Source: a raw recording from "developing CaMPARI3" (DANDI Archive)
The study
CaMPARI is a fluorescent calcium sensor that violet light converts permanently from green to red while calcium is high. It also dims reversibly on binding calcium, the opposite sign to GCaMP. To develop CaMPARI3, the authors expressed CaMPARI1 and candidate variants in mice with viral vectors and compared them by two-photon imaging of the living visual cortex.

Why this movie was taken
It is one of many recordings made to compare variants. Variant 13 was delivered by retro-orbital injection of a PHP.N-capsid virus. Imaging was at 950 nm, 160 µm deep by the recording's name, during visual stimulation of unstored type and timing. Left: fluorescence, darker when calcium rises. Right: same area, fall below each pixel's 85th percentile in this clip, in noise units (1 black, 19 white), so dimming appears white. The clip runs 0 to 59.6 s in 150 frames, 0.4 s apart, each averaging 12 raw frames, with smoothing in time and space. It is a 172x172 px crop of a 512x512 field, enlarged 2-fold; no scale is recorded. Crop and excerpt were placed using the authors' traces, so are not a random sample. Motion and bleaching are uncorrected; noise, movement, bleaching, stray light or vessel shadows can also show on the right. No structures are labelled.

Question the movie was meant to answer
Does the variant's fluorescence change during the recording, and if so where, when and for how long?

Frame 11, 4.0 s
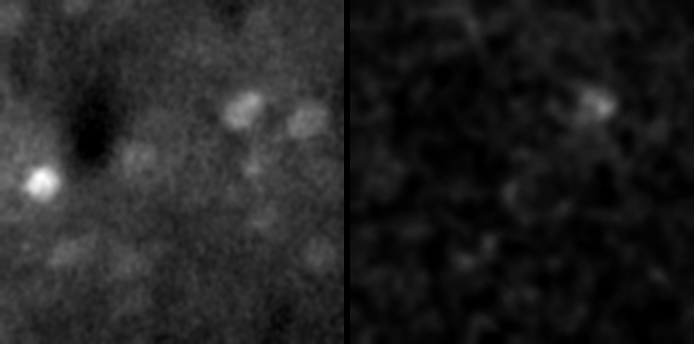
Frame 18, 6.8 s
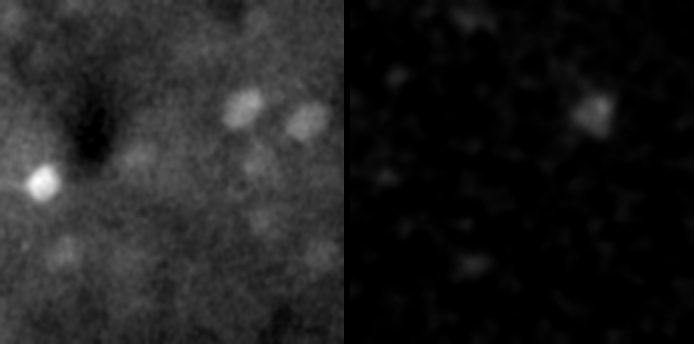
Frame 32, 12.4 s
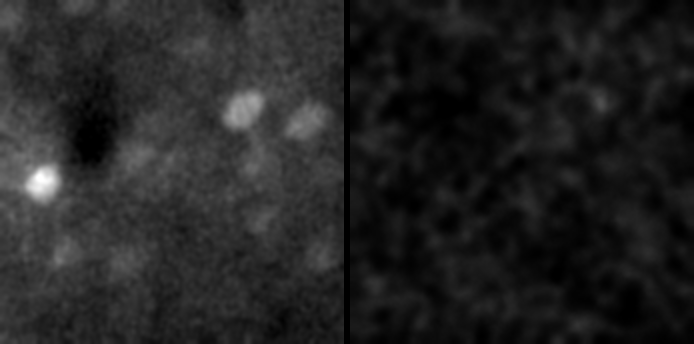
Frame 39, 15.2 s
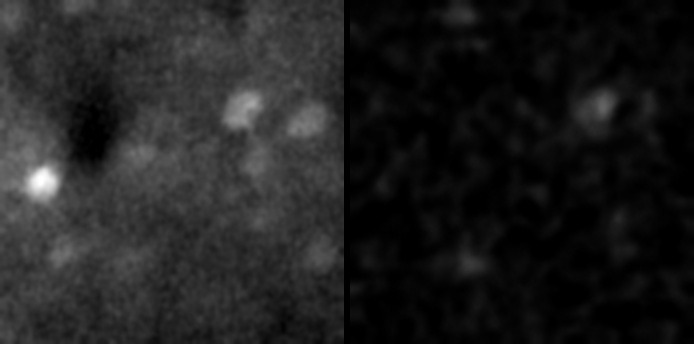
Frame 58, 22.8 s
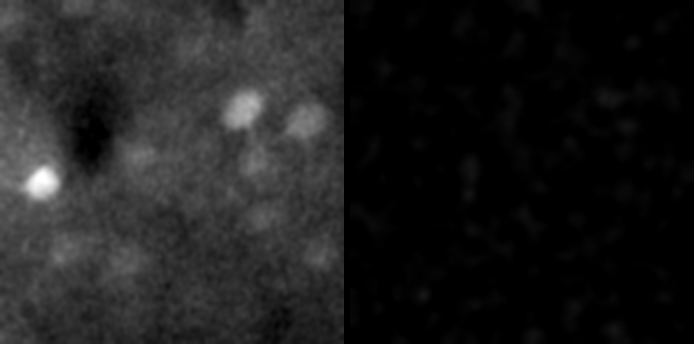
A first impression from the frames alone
The active neuron's responses repeat after four cycles, as orientation tuning to an ordered grating series would. Seen: counting cycles of about 8 s, the soma responds clearly near 4 and 12 s, little near 20 and 28 s, clearly near 36 and 44 s, weakly near 52 s, and not by 59.6 s. The pattern (yes, yes, little, little) recurs after about 32 s, or four cycles, and each response in the second half is larger than its partner in the first (36 vs 4, 44 vs 12, 52 vs 20 s). Known: many layer 2/3 neurons in mouse visual cortex prefer one orientation, and some prefer one of its two directions. Inference: if eight directions were shown in order in 45-degree steps, partners four cycles apart would share an orientation and differ by 180 degrees. The cell would then be orientation tuned with a bias toward the directions of the second half. The earlier notes mention tuning but not this pairing. One series is too little to exclude chance or changing arousal, and the stimulus order is unknown.

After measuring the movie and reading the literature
Neuron follows an 8-second rhythm; tuning unproven
One mouse visual neuron dims in step with an 8-second rhythm found in all six recordings examined, probably the visual stimulus, but one minute holds too few responses to show that its strong and weak responses repeat every four stimuli because of orientation tuning.

In the cortex of this mouse one bright neuron dims repeatedly, as CaMPARI does when calcium rises. The first reader saw the responses return to the same order after four 8 s cycles and read this as orientation tuning to an ordered grating series. The decisive tests, an eight-cycle repeat in the full recording and a stimulus log, could not be run.

The dips are real. The tissue is still to within 0.1 px, and the cell loses 17.7, 15.8, 3.2, 6.0, 27.7, 19.4 and 13.6% of its fluorescence in successive cycles. Strong, strong, weak, weak, strong, strong holds, and 3 of 3 later partners are larger. But 52 s is intermediate, not weak, and the first dip begins well before 4 s. The excerpt was chosen around the largest dip, which favours a larger second half.

The 8 s rhythm is very probably the stimulus. It is present in 6 of 6 movies, at a common phase counted from the start of each recording (p=0.0002), though onsets are tight in only four. Earlier indicator work used 4 s blank, 4 s grating, eight directions and five repeats, 320 s in all; these recordings last 321 s. The nearest paper, on CaMPARI1 and 2, used eight directions, five repeats and 950 nm. That these movies used the same protocol is inferred.

The four-cycle repeat is not shown. With three pairs, shuffling reproduces the match in 23% of orders, and cycles five apart match better. That test would miss most truly tuned cells (power 7-23%), so it refutes nothing. Pooled cells from all six movies show no four-cycle similarity; a simulated pool would show it unless trial noise is high. A cell elsewhere in the same mouse responded on trials three apart, in a drifting movie and during large field events.

Some of the pattern is shared. Four of four distant patches co-vary with the cell, r 0.80-0.90, but without the largest event r is 0.64-0.80 and no longer significant. Coherent neuropil responses and shared gain in V1 are known, and a shared signal may itself depend on direction. One trial favours selectivity: at 28 s the field responds normally and the cell falls 2.7-5.4 SD short. That is one trial, noticed afterwards.

I conclude that one V1 neuron was recorded responding to a probable 8 s stimulus. Its response size probably mixes a shared fluctuation with some selectivity (about 55%). Ordered orientation tuning with a direction bias remains possible, at about 15-20%. Cause is untested, and nothing here extends beyond this cell except the rhythm.

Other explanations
1. Orientation tuning in an ordered 45-degree series with bias to second-half directions (about 20%). For: protocol fits; 28 s shortfall; residual half-repeat p=0.019 after removing one patch. Against: p=0.086, 0.105, 0.35 for the other three; raw p=0.23; 52 s is four times 20 s; no lag-4 similarity in pooled cells, which simulated tuned cells would show unless noise is high. A cell in the same mouse's other3 movie responds on trials 20 and 23, three apart (25 and 23%, others 2-5%), though both are also large field events there and the movie drifts.

2. Tuning with random direction order (about 25%; one form of the best explanation, so these figures overlap). For: 28 s shortfall. Cannot be tested without the log.

3. Purely shared gain, arousal or anaesthetic change, no tuning (about 15%). For: field correlation. Against: 28 s shortfall; correlation weaker without 36 s. Shared signal can itself be stimulus-driven: neuropil carries direction information (PMC5519560).

4. Neuropil contamination of the soma (under 5%). Soma dips are 1.2-4 times the field's in percent and survive subtraction.

5. Motion, focus, bleaching (under 5%). Shifts at most 0.1 px; the very bright cell does not follow the pattern.

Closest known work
Nearest: PMC9871923 (opened, passages): CaMPARI1/2 dimming in V1 at 950 nm and 30 frames/s, gratings in 8 directions, 4 s on, 4 or 8 s gray, 5 repeats, tuned and oriented cells by ANOVA. Same: sensor family, readout, likely stimulus. Left as new here: only that variant 13, given through the blood, shows 8 s-locked dimming in this cell.

PMC6202339 (opened, passages): CaMPARI2 in V1, 8 directions, 4 s on and 8 s blank, example traces and OSI. Differs: sensor, 12 s cycle.

PMC4846379 (opened, Methods): 4 s blank then 4 s grating, 8 directions 45 degrees apart, 5 trials, 320 s. Matches the timing; red indicators; order not stated.

PMC10570384 (opened, passages): CaMPARI2 photoconversion in V1, a jGCaMP7s grating movie with 4 s on and 4 s gray, and a PHP.N CaMPARI2 virus. Order not found.

PMC5519560 (opened, passages): mouse V1 neuropil responds to gratings more reliably than somata, is coherent over 200 um and carries direction information. Same kind of shared field signal; OGB and GCaMP6s.

PMC4534383 (opened, passages): V1 trial variability shared through gain and offset, in anaesthetised cat and awake mouse electrophysiology.

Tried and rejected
Lag-32 s autocorrelation as proof of a half-repeat: rejected, 40 s is nearly as high in the soma and the field peaks at both. Permutation of seven amplitudes: not significant, but power only 7-23%. Half-repeat in the field itself: p=0.038 in one patch, 0.37-0.63 in three. Pooled lag-4 similarity: none; automatic ROIs, many weak; power depends on unknown noise, and the control was simulated, not a real tuned cell. Regression on field amplitude: p 0.019-0.35 by patch, so no patch was treated as decisive. Field correlation without 36 s: no longer significant, so the shared-amplitude claim was lowered.

Processing: 12-frame averaging and 0.4 s smoothing cannot make an 8 s rhythm or its common phase. The excerpt was centred on the clearest dip, which can make 36 s the largest response, exaggerate 'second half larger', and inflate the field correlation. The right panel shares one baseline per pixel, so amplitudes were taken from the left panel, decoded from 8-bit video.

